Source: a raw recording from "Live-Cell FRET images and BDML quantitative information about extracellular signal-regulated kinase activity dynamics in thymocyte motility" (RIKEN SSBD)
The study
Two-photon time-lapse imaging (840 nm) of T-lineage cells from Lck-EKAREV-NLS mice, which carry a nuclear FRET biosensor whose FRET/CFP ratio rises with ERK activity. Recordings cover lymph node in a living mouse, an explanted thymic lobe and thymic slices.

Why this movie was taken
It is one of several recordings of resident thymocytes in the cortex of living vibratome slices of mouse thymus; no treatment is recorded. Left panel: green = biosensor (CFP + FRET); magenta = red channel (tdKeima in non-T cells, and autofluorescence); blue = probably collagen second harmonic; white = autofluorescent cells. Right panel, same field: FRET/CFP ratio from blue (0.98, lower ERK activity) through green and yellow to red (1.99, higher), brightness following intensity. Colours of autofluorescent bodies and dim gaps do not report ERK; the scale is not comparable between movies. Channel identities are inferred. Each panel is 99 µm wide. 20 frames, about 15 s apart, 0 to 4.8 min, starting 3.3 min into the acquisition. Middle of 3 planes 3 µm apart, so cells can leave the plane; smoothed, offset subtracted, no drift or bleaching correction.

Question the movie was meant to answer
How do thymocytes in the cortex move, and does their ERK activity vary between cells or over time, and with movement?

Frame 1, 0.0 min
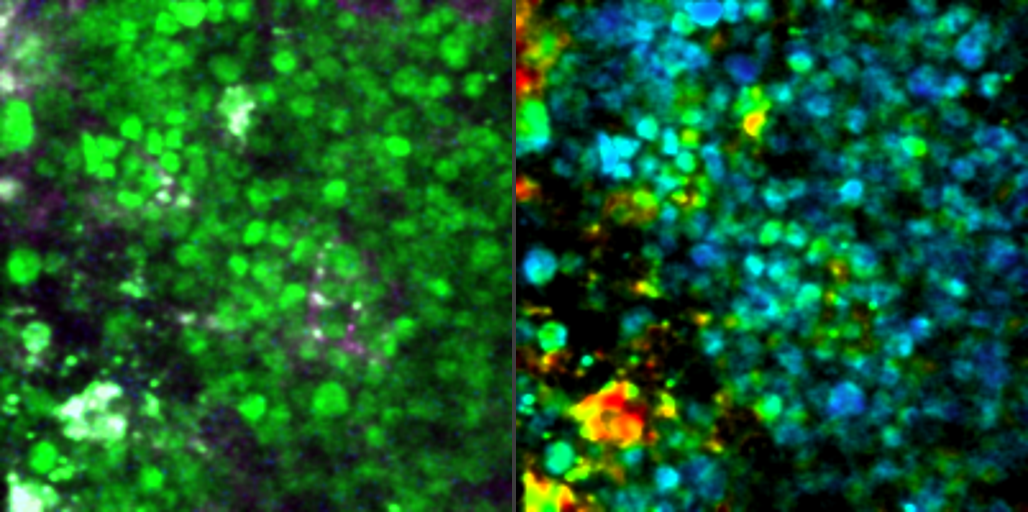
This is the cortex of a living thymus slice, where immature thymocytes, mostly CD4⁺CD8⁺ double positives in normal cortex, pack around epithelial cells and macrophages. They crawl through this meshwork sampling self-peptide–MHC. T-cell receptor engagement can activate ERK through Ras, Raf and MEK, helping decide positive selection or death, and may also alter motility. EKAREV-NLS reads ERK activity in each nucleus: phosphorylation folds the sensor and raises FRET/CFP. The recording asks whether that activity differs between neighbours, fluctuates, or tracks with movement.

At the start, thymocytes fill most of the field as closely packed nuclei roughly 4–5 µm across, with a few larger ones that may be blasts. ERK activity is already uneven: most nuclei sit low on the scale, while scattered cells, including some beside low-ratio neighbours, are intermediate. Sensor brightness varies too, and the tight group of bright nuclei in the close-up is mostly low to lower-intermediate, so strong expression does not mean high ERK activity. The highest apparent ratios belong to autofluorescent, probably macrophage, bodies and do not report ERK. Around some of them lies a thymocyte-poor area strewn with small fragments, possibly dying-cell debris or slicing damage. Motility cannot be judged from one frame.

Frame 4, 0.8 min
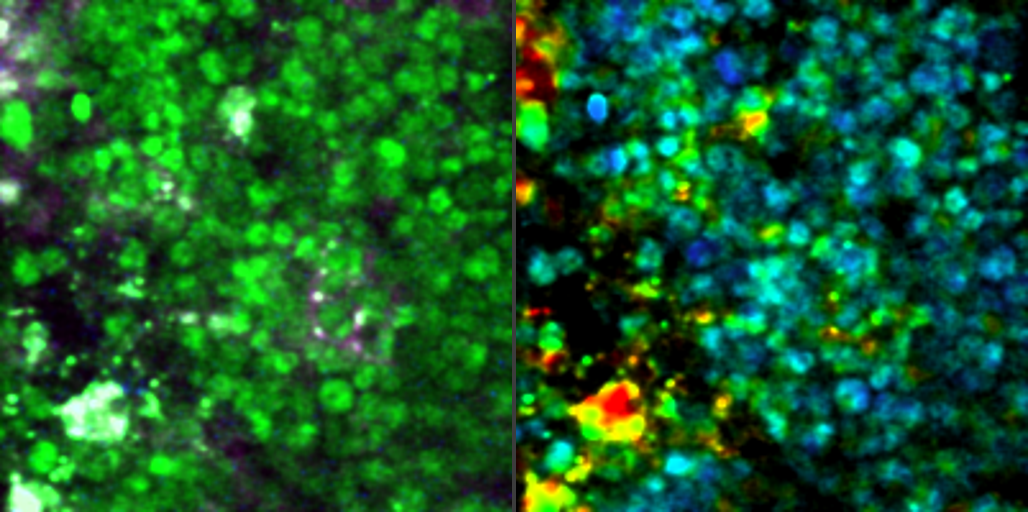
Thymocytes are crawling and rearranging within tens of seconds, while the autofluorescent bodies hold their places, so this is cell movement rather than slice drift. The tight group of bright nuclei breaks up within the first 15 s. Some members probably squeezed past neighbours and others left the plane; a large elongated nucleus that appears once, at about 0.5 min, beside the thymocyte-poor area shows how quickly a cell can enter and leave view. The bright low-ratio nucleus now isolated near the upper left edge may have come from that group; if it is the same nucleus over the last 15 s, it moved about 4 µm and lengthened, as expected of a nucleus carried by a crawling cell.

Others barely move: the large, probably blast nucleus stays at low ERK, while a row of neighbours near the centre holds intermediate ratios until about 0.5 min. Slow cells therefore occupy both ERK states. One nucleus beside the red-channel cell, probably stroma, holds its place within about 1–2 µm while its ratio climbs from low (about 1.15) to intermediate (about 1.45). That could be ERK switching on, but an autofluorescent spot lies close by and four frames cannot settle it.

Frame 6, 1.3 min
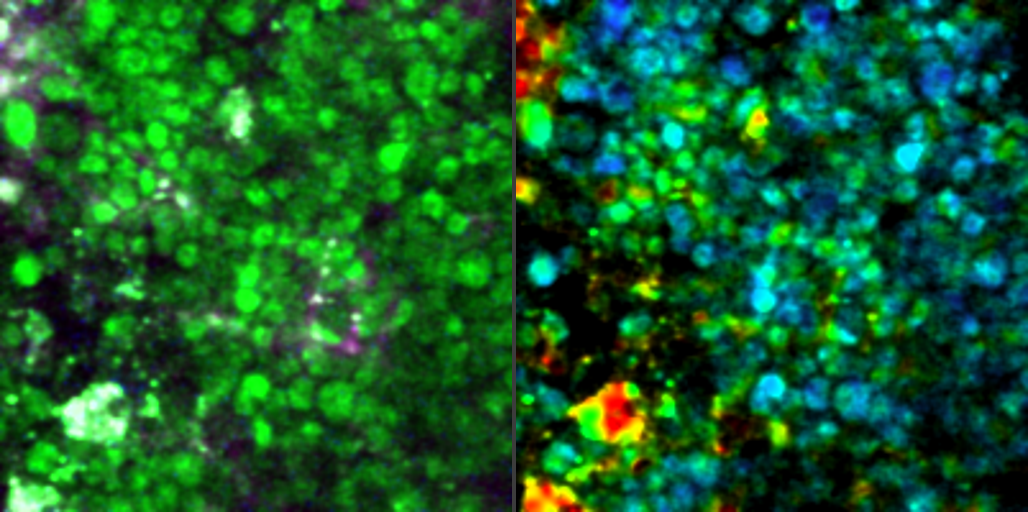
Thymocytes keep turning over within the crowded plane, mixing slow deformation with abrupt entry and exit. The isolated bright, low-ratio nucleus near the upper left goes from upright to sideways while shifting about 2 µm, then dims by 1.3 min. A fainter low-ratio nucleus lies about 3–4 µm away, so the cell may have crept on as it tilted out of focus rather than left. A bright nucleus appears about 16 µm from the large, probably blast nucleus within the last 15 s, and another sharpens near the centre; both have low ratios, so arrival in view is not accompanied by high ERK activity.

Other cells hold position. The big elongated nucleus at the left edge stays intermediate, the probable blast stays low, and a bright low-ratio nucleus to the right reshapes in place. The nucleus beside the red-channel cell dims but keeps its intermediate ratio, so its earlier climb was no one-frame flicker. Intermediate nuclei persist around the small autofluorescent spots in the upper left, possibly through shared local signals, though spillover could raise their apparent ratio. A nucleus beside the thymocyte-poor area brightens as its ratio dips and recovers, more likely a focus change than an ERK pulse.

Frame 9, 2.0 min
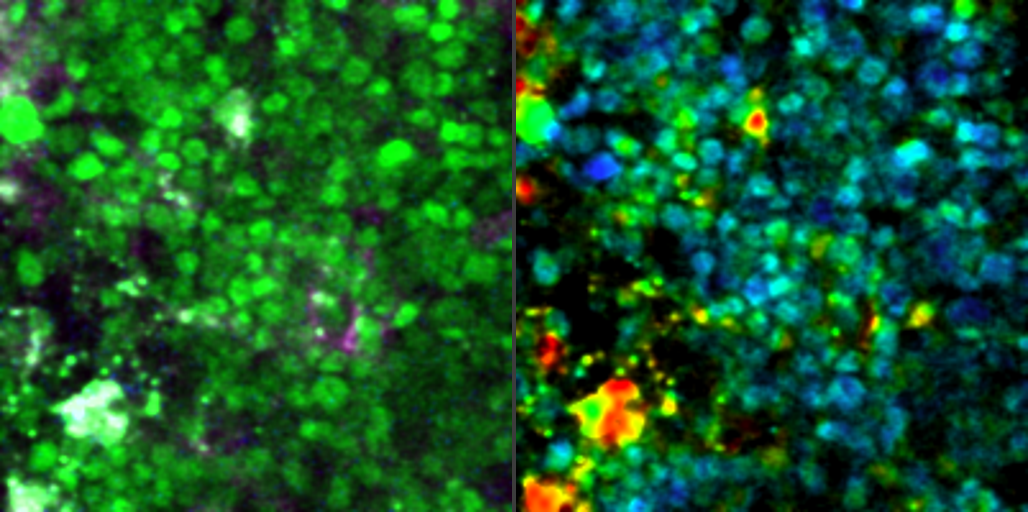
One thymocyte that stays put now shows the clearest ERK rise so far, while others keep threading through the plane. Beside the red-channel cell, the elongated nucleus climbs from an intermediate ratio of about 1.4 at 1.3 min to a high one of about 1.7 at 2.0 min, shifting less than 1 µm, while its dim neighbour stays very low. The sensor brightens over the same 45 s and the red signal over the nucleus does not grow, so spillover is unlikely to explain the climb, although a second cell could have replaced the first when it was dim. TCR contact is a reasonable guess: in thymic slices, positively selecting TCR signals last minutes and can come with a migratory pause (PMC8116051). The red-channel cell does not identify a ligand.

Elsewhere, one of the two bright nuclei near the centre weakens and its partner stays, while the bright nucleus to the left of the probable blast is gone by 1.8 min, probably crossing in depth. A very low-ratio nucleus in the upper left, faint at 1.3 min, brightens almost in place beside intermediate cells. The blast and the reshaping bright nucleus to the right stay low, so stillness alone does not predict high ERK activity.

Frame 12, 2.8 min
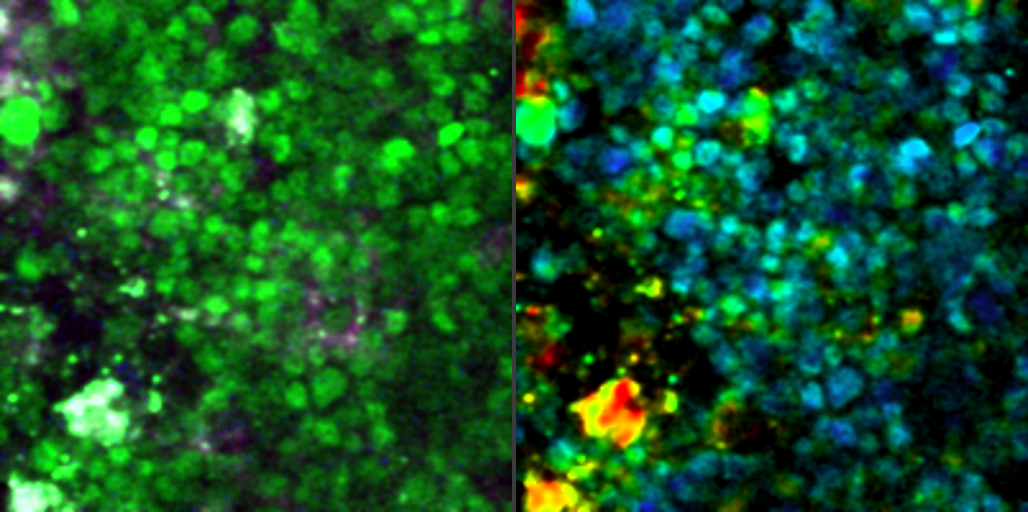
Thymocytes keep passing through this plane at low ERK activity, while some cells that stay put hold intermediate levels. At the rim of the thymocyte-poor area, one low-ratio nucleus shifts about 2–3 µm by 2.5 min, and two others sharpen nearby. By 2.8 min the first has faded and the second dimmed, probably crossing in depth, while the third place still holds a bright nucleus whose ratio dipped for a single frame and returned. A dip that brief fits measurement noise or an overlapping cell better than ERK signalling. The very low-ratio nucleus in the upper left shifts about 2 µm and dims by 2.8 min without leaving its low state.

Near the upright autofluorescent body, low- and intermediate-ratio nuclei remain side by side for about 45 s. Differences that persist this long suggest each cell's own signalling history rather than a shared local cue. The elongated nucleus near the red-channel cell shifts about 2 µm, rounds and dims but keeps its high ratio. That persistence fits sustained ERK activity, possibly from TCR contact. From 2.5 min, however, the red signal over it grows as the sensor dims, so this part of the plateau is less secure than the earlier climb.

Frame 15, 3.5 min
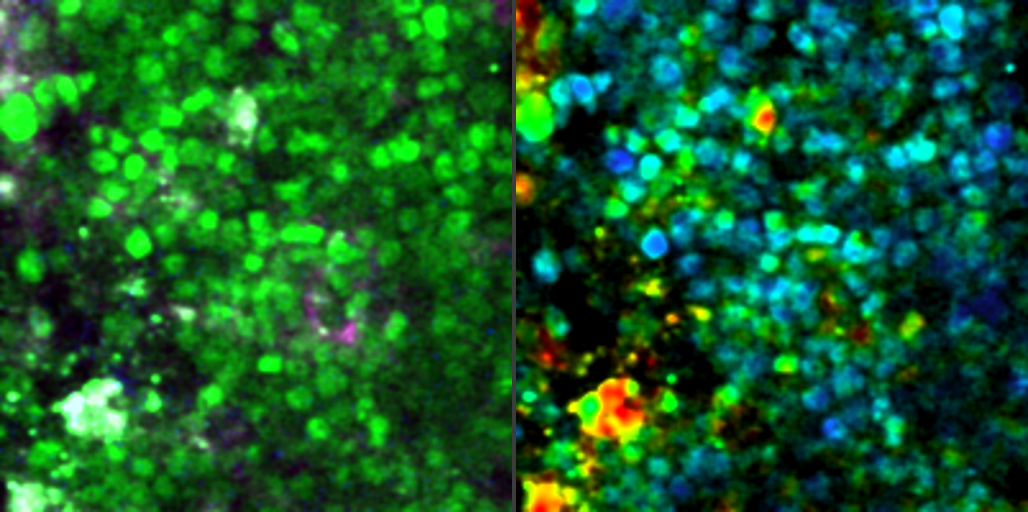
Thymocytes keep replacing one another in this plane, and the newcomers differ in ERK activity. Several nuclei dim at 3.0 min, then many sharpen across the upper and left field by 3.3–3.5 min; so many at once may partly reflect a slight focus shift rather than crawling alone. Low-ratio nuclei appear beside the big left-edge nucleus, and a bright low-ratio one at the rim of the thymocyte-poor area at 3.5 min, while others in the upper left arrive at lower-intermediate ratios. Among them, one very low-ratio nucleus stays put throughout, brightening without leaving its state. Its neighbours therefore do not set its ERK level.

The large, probably blast nucleus below the red-channel cell is fainter than at the start but keeps its place, still low. Near that cell, the high-ratio nucleus stays elevated, but its ratio falls from about 1.75 to 1.6 after it brightens at 3.3 min. That fits declining ERK activity, but also a smaller share of autofluorescence in the mix, so only part of the earlier high reading may be ERK. No clear ERK pulse accompanies movement.

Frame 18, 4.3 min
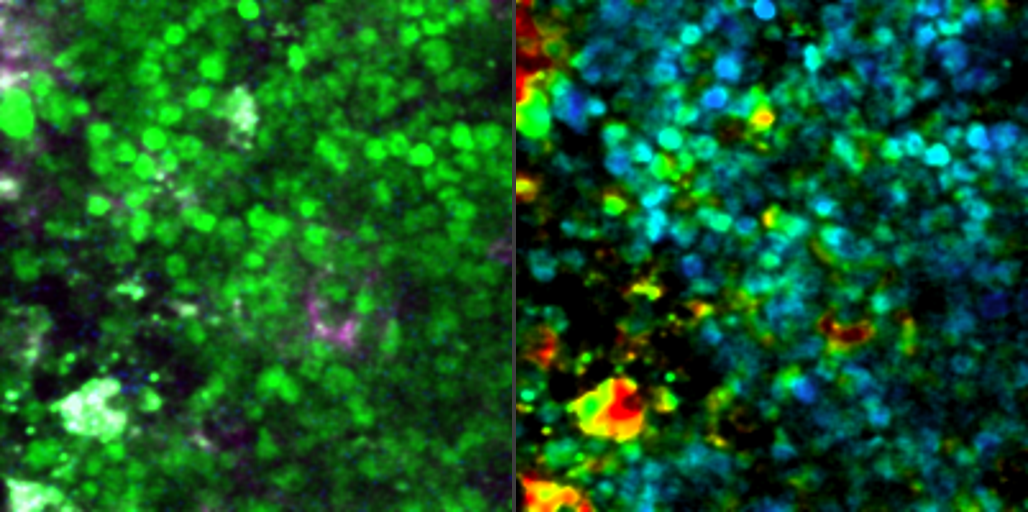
Thymocytes keep crawling through the cortex, and one newly arrived cell shows a brief, uncertain ERK fall. Just below the red-channel cell, a nucleus that becomes bright at 3.5 min reads about 1.5, then drops to about 1.35 within 15 s and stays near 1.3 at 4.0 min while moving about 1.7 µm. Phosphatases could be reversing the sensor's phosphorylation, but the high value lasts one frame, as the nucleus comes into view, and swings of this size occur elsewhere without a lasting change. By 4.3 min the cell has moved on by about 2 µm and lies against a low-ratio neighbour, their edges hard to separate.

Near the top, probably one low-ratio nucleus creeps about 4 µm over 45 s, elongating by 4.0 min without an ERK rise. Two stationary nuclei in the upper left differ: the very low-ratio one stays low, while an intermediate neighbour reads higher by 4.3 min. An autofluorescent fringe appears beside that neighbour, so spillover may explain its rise. The high-ratio nucleus beside the red-channel cell remains elevated but is fading. ERK changes still show no consistent link with movement.

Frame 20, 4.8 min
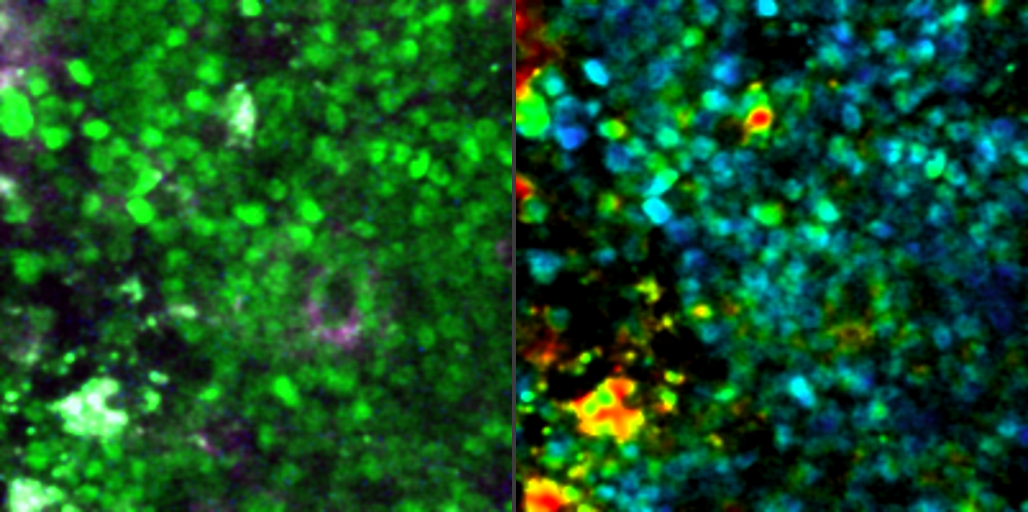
Thymocytes go on crawling to the end, and ERK changes in the last frames are small. In the upper left, a nearly stationary nucleus climbs from about 1.36 to 1.5 in three consecutive frames, but it already read about 1.4 at 4.0 min and its ratio is uneven at 4.8 min. Raf–MEK–ERK signalling after TCR contact could be building; measurement scatter or an overlapping cell would look the same. The typical ratio across the field does not change, so a field-wide drift is unlikely.

Above it, a bright elongated nucleus appears at 4.5 min and advances about 3 µm in 15 s, still low. Two tapered nuclei nearby brighten end to end by 4.8 min, also fairly low, perhaps squeezing past each other. Below the red-channel cell, the two touching nuclei become one elongated, low-ratio outline, so one has probably slid over or replaced the other. The high-ratio nucleus beside the red-channel cell fades from view, leaving the end of its ERK course unresolved.

Overall, ERK varies between cells far more clearly than within them. The main exception is that nucleus beside the red-channel cell, which rose over minutes while almost still; no consistent link to movement emerges over these five minutes.

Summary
Thymocytes in this cortical slice crawl through a crowded meshwork, where contacts with self-peptide–MHC can activate ERK through the T-cell receptor. The sensor reports the resulting ERK activity in each nucleus, but not the contact that caused it.

At 0.0 min most nuclei read low, with intermediate cells scattered among them. A tight group of bright nuclei breaks up within 15 s. From 0.8 to 2.8 min nuclei shift by a few micrometres, reshape and pass in and out of the plane, while the autofluorescent, probably macrophage, bodies hold position. Some nuclei stay put throughout, including a probable blast at low ERK, which dims, and the large left-edge nucleus at intermediate ERK. Beside the red-channel cell, an almost stationary nucleus climbs from low at 0.3 min to intermediate at 0.8 min and high by 2.0–2.8 min, then declines somewhat and fades. Many nuclei sharpen together around 3.3–3.5 min, perhaps partly from a focus shift. The population shows no shared ERK change.

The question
The movie answers this partly. Thymocytes move heterogeneously: some creep about 2–5 µm over 15–45 s, others stay for minutes, and many leave the plane, so speeds and directions are poorly sampled. ERK activity clearly appears to differ between neighbours, as at 0.0, 2.8 and 3.5 min. Change over time has one credible case, the climb of about 0.6 ratio units beside the red-channel cell, the largest sustained change among the nuclei that could be followed and several times the usual frame-to-frame scatter. It occurred in a nearly still cell, as expected if TCR signalling comes with a migratory pause (PMC8116051), but identity is not certain and autofluorescence may lift the later values. A fall at 3.5–4.0 min and a rise by 4.8 min are close to the scatter. Slower nuclei tend to read slightly higher, here and in a second cortical recording, but the trend is weak, fades when net displacement is used, and many still cells are low. Few long tracks, 15 s sampling and one plane leave the link with movement open.

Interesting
First, the red-channel cell outlines at least two rounded compartments, about 8 µm wide, from the start. A sensor-positive nucleus lies within the upper outline early on; sensor signal inside the lower one weakens until it is a dim gap by about 4 min. It could be stroma enclosing thymocytes, as in thymic nurse cells, where cortical epithelial cells hold thymocytes (PMC2275925), or processes passing between cells, and the later gap could be its own unlabelled nucleus. Confidence in close wrapping is moderate, in full enclosure low; full-depth imaging with membrane, keratin and macrophage markers would test it.

Second, small sensor-positive or autofluorescent fragments persist in the thymocyte-poor area beside the large autofluorescent body. This could be a site where macrophages clear dying thymocytes, since death and engulfment are closely coupled in thymic slices (PMC3660248), or slicing damage. I am moderately sure the fragments are debris, but engulfment was not seen. Caspase and phagocyte reporters, compared at different depths from the cut face, would separate these.

Third, the nucleus that rises beside the red-channel cell could be a thymocyte receiving a selecting signal from that cell, or only passing it while signalling for another reason. Confidence that ERK rose is moderate, that the red-channel cell caused it low; calcium imaging with the ERK sensor, an MEK inhibitor and MHC-deficient slices would tell.

